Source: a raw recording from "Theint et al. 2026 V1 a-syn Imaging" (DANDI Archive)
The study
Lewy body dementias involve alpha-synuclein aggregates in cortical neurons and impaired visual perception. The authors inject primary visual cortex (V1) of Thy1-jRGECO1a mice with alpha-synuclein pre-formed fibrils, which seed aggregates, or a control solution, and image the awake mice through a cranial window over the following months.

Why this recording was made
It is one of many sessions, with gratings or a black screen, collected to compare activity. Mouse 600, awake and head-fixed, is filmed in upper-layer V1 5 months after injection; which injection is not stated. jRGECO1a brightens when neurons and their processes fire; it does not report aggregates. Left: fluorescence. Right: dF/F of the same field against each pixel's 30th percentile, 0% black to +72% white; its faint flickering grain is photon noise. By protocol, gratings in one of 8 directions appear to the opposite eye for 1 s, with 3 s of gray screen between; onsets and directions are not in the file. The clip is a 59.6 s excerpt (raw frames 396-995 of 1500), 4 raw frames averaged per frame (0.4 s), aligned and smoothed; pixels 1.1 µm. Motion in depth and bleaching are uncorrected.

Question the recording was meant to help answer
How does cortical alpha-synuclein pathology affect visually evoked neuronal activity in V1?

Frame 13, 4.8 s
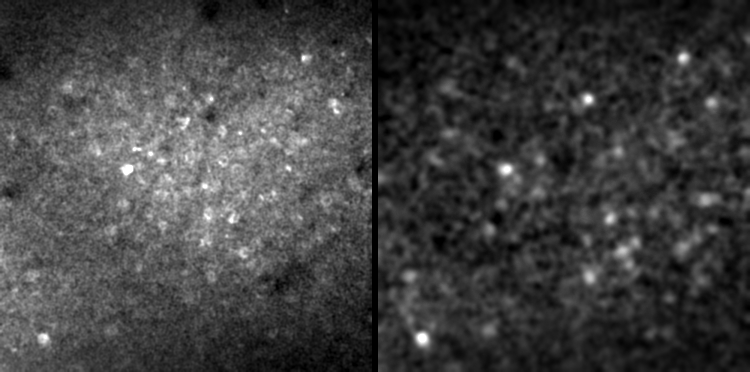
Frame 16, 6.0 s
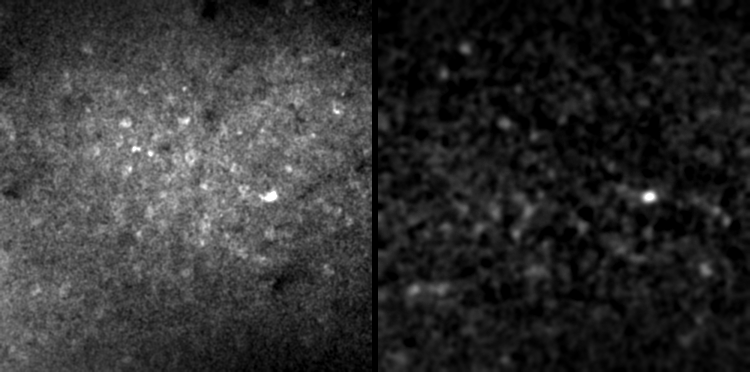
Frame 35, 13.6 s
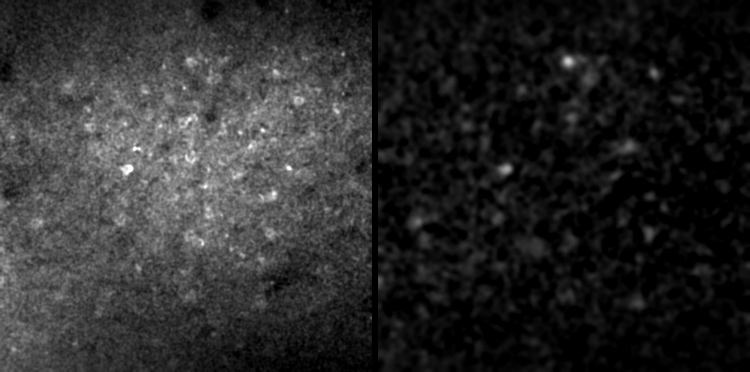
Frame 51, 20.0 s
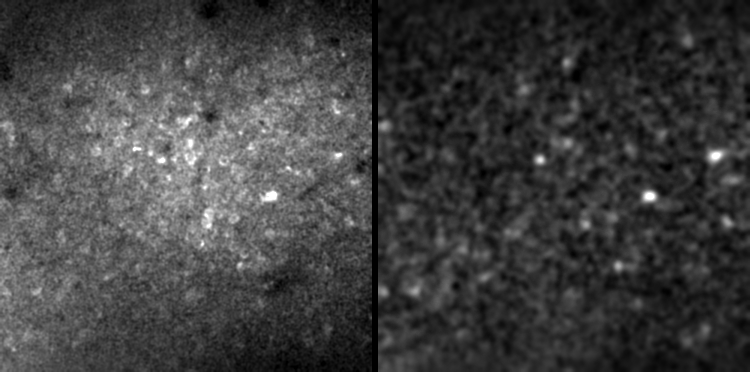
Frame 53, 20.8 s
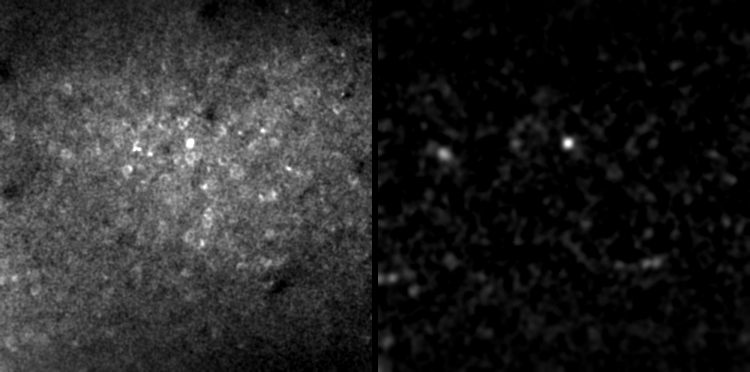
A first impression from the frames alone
Possible 32 s repeat: both cells reuse the same slots of an eight-step stimulus sequence. The notes establish 4 s timing but do not test the longer period expected if 8 directions at 4 s each repeat in fixed order (8 x 4 = 32 s). Seen: the corner cell fires near 4.8, 24.4, 36.4 and 56.8 s, which form two pairs 32 s apart within one frame (4.8/36.4 and 24.4/56.8). The left-of-centre cell's strong bouts in the first 32 s are near 4.8, 12.4, 24.4 and 28.4 s. After 32 s its only noted bouts are near 36.4, 44.4 and 56.4 s, which match the first three shifted by 32 s. The fourth would fall near 60.4 s, just after the clip ends. It starts no clear bout near 20 s or near 52 s. Inference: the order may be fixed and these cells may respond to the same few directions, which would recover tuning without a stimulus log. My own count: if four of 15 cycles were chosen at random, two pairs exactly 8 cycles apart would arise in 21 of 1365 cases. The pattern was picked after the fact, and the order may be random.

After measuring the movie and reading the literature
Gratings may repeat in order every 32 seconds
Two brain cells that brighten again after 32 seconds are only a weak hint in this film, but four films pooled suggest that the eight moving patterns came in one repeating order, which would be a feature of the experiment and not of the disease.

What could not be tested comes first. The stimulus log, the paper's Methods and the raw frames after this clip were all out of reach, so the grating order is inferred, never seen.

A V1 neuron tuned to direction fires when its grating returns. If eight directions, one every 4 s, come in a fixed order, each tuned cell should repeat after 32 s. The first reader suspected this from two cells.

The corner cell does what was described: it peaks at 4.8, 24.8, 36.4 and 56.8 s, in pairs 31.6 and 32.0 s apart. The left-of-centre cell's largest responses also line up at 32 s (r 0.69). But the reader's list was selective: this cell also rises near 0.8, 8, 16 and 20.4 s, and those rises mostly do not return. The p values of 0.006 and 0.027 are for cells picked for the pattern.

Elsewhere in this movie the evidence is mixed. Event intervals over 126 separate ROIs show no significant excess (p 0.19-0.35), and 4 of 15 cycles find their closest match eight cycles away (p about 0.07; 2-3 of 15). This movie cannot carry the claim.

Four grating movies from three mice carry it better. In them 16 of 60 cycles have their closest match exactly eight cycles away, against 4.7 expected (max-statistic p 0.004). The excess holds without the main movie (12 of 45, p 0.018) and with all ROIs (15 of 60, p 0.01), and black-screen movies show 1 of 30. Event intervals agree. Spacings of 3, 5 and 11 cycles are raised too, as an eight-step cycle predicts. Cells locked to 4 s are common under gratings and near chance on black, so the method detects the stimulus where it exists.

The repeat is far from complete. Forty-four of 60 cycles do not pair at eight, and only 14 of 69 strongly responding cells fire again on schedule, against 8.4 expected. Mouse 909 fails the nearest-match test, and its whole-field brightness correlates at 32 s, which leaves room for arousal or motion. Unreliable responses would explain incomplete pairing; so would random order with lucky matches. No repeated or spliced frames were found, but each excerpt holds only 15 cycles.

A fixed order remains the best account, at about 0.7 for these four recordings. The nearest opened paper, PMC6181368, shows tuned responses to eight directions with this indicator when the directions are known; only the inference of a hidden order is left. That would be a property of the protocol, not of cortex or synuclein. The log would settle it.

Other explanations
Random or block-random order with chance matches (about 0.24). For: incomplete pairing, low re-firing, hand-picked cells, weak main movie. Against: the pooled lag-8 peak and its absence on black. In a toy simulation with assumed tuning, block-random order gave medians of about -0.06 to -0.07 and fixed order with reliable responses 0.05-0.07; with unreliable responses (0.2) the two could not be told apart. Observed lag-8: 0.17, 0.08, 0.05, and 0.00 in main.
Arousal, motion or slow drift (about 0.05). For: whole-field brightness itself correlates at 32 s in main (0.37, but 0.36 at 40 s) and in mouse 909 (0.48, the highest of five lags tested); main has the largest shifts; black movie other6 reached p 0.026 in one test with 11 cells and other5 p 0.038 in another with 11. Against: neuropil-normalised traces, common signal removed per cycle, no pooled black-screen excess; the movies with the clearest lag 8 have brightness correlations of only 0.22 and 0.04.
Cortical memory or replay (about 0.01): no counterpart on black; no test supports it.
One seeded random list shared by sessions: no consistent alignment, a weak test.
Processing: frames 79-81 apart are no more alike than neighbours in any movie, so no splice or repeat made it. Averaging 4 raw frames, one fixed 30th-percentile baseline (not used for my left-panel traces) and rigid alignment have no 32 s period. The 60 s excerpt holds only 15 cycles and seven lag-8 pairs per movie, so chance matches remain the main danger of excerpting.

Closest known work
Nearest opened: PMC6181368 (passages), Thy1-jRGECO1a mouse V1, gratings in 8 directions, tuned cells with repeated trials. Same indicator and stimulus type; anaesthetised, directions known, order not inferred. What is left as new is only the indirect inference of this deposit's unlogged order, not any biology.
PMC9981605 (passages): mouse V1 two-photon imaging of random against predictably rotating gratings; there the order was controlled and affected gain.
PMC7092962 (passages): repeated 16-direction gratings in mouse V1; no order inference.
PMC8643497 (passages): alpha-synuclein seeding and cortical two-photon imaging; no visual-stimulus passage matched.
One search aimed at recovering stimulus order from activity found no match in the results listed.

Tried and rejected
First trial-phase choice was noise-driven: lag 8 only in mouse 698 (p 0.0006), mouse 909 p 0.026, main 0.44, mouse 600 at 1 month 0.35; replaced by per-cell phases. Frame-level population correlation: 32 s top in mouse 698, a raised tooth in 909 and 600 at 1 month, small in main (top lag 27.6 s), absent on black. Cycle-permutation of whole 10-frame patterns, 4 s mean removed: all-cell lag-8 p 0.21 main, <0.001 mouse 698, 0.11 mouse 909, 0.05 mouse 600 at 1 month; locked cells 0.04, 0.05, 0.004, 0.003, but main's max-statistic p 0.39. Period-8 replicate test excluding lag 8: main p 0.037, others 0.07-0.56. One list common to mice: no alignment. Strong cells re-firing at +8 in mouse 600 at 1 month: 4 of 41 against 0.11 base, 7 of 40 against 0.12 after deduplication. Nearest-match counts vary with ROI choice: main 2-4, mouse 698 3-7, mouse 909 1-2, mouse 600 at 1 month 3-7 of 15.

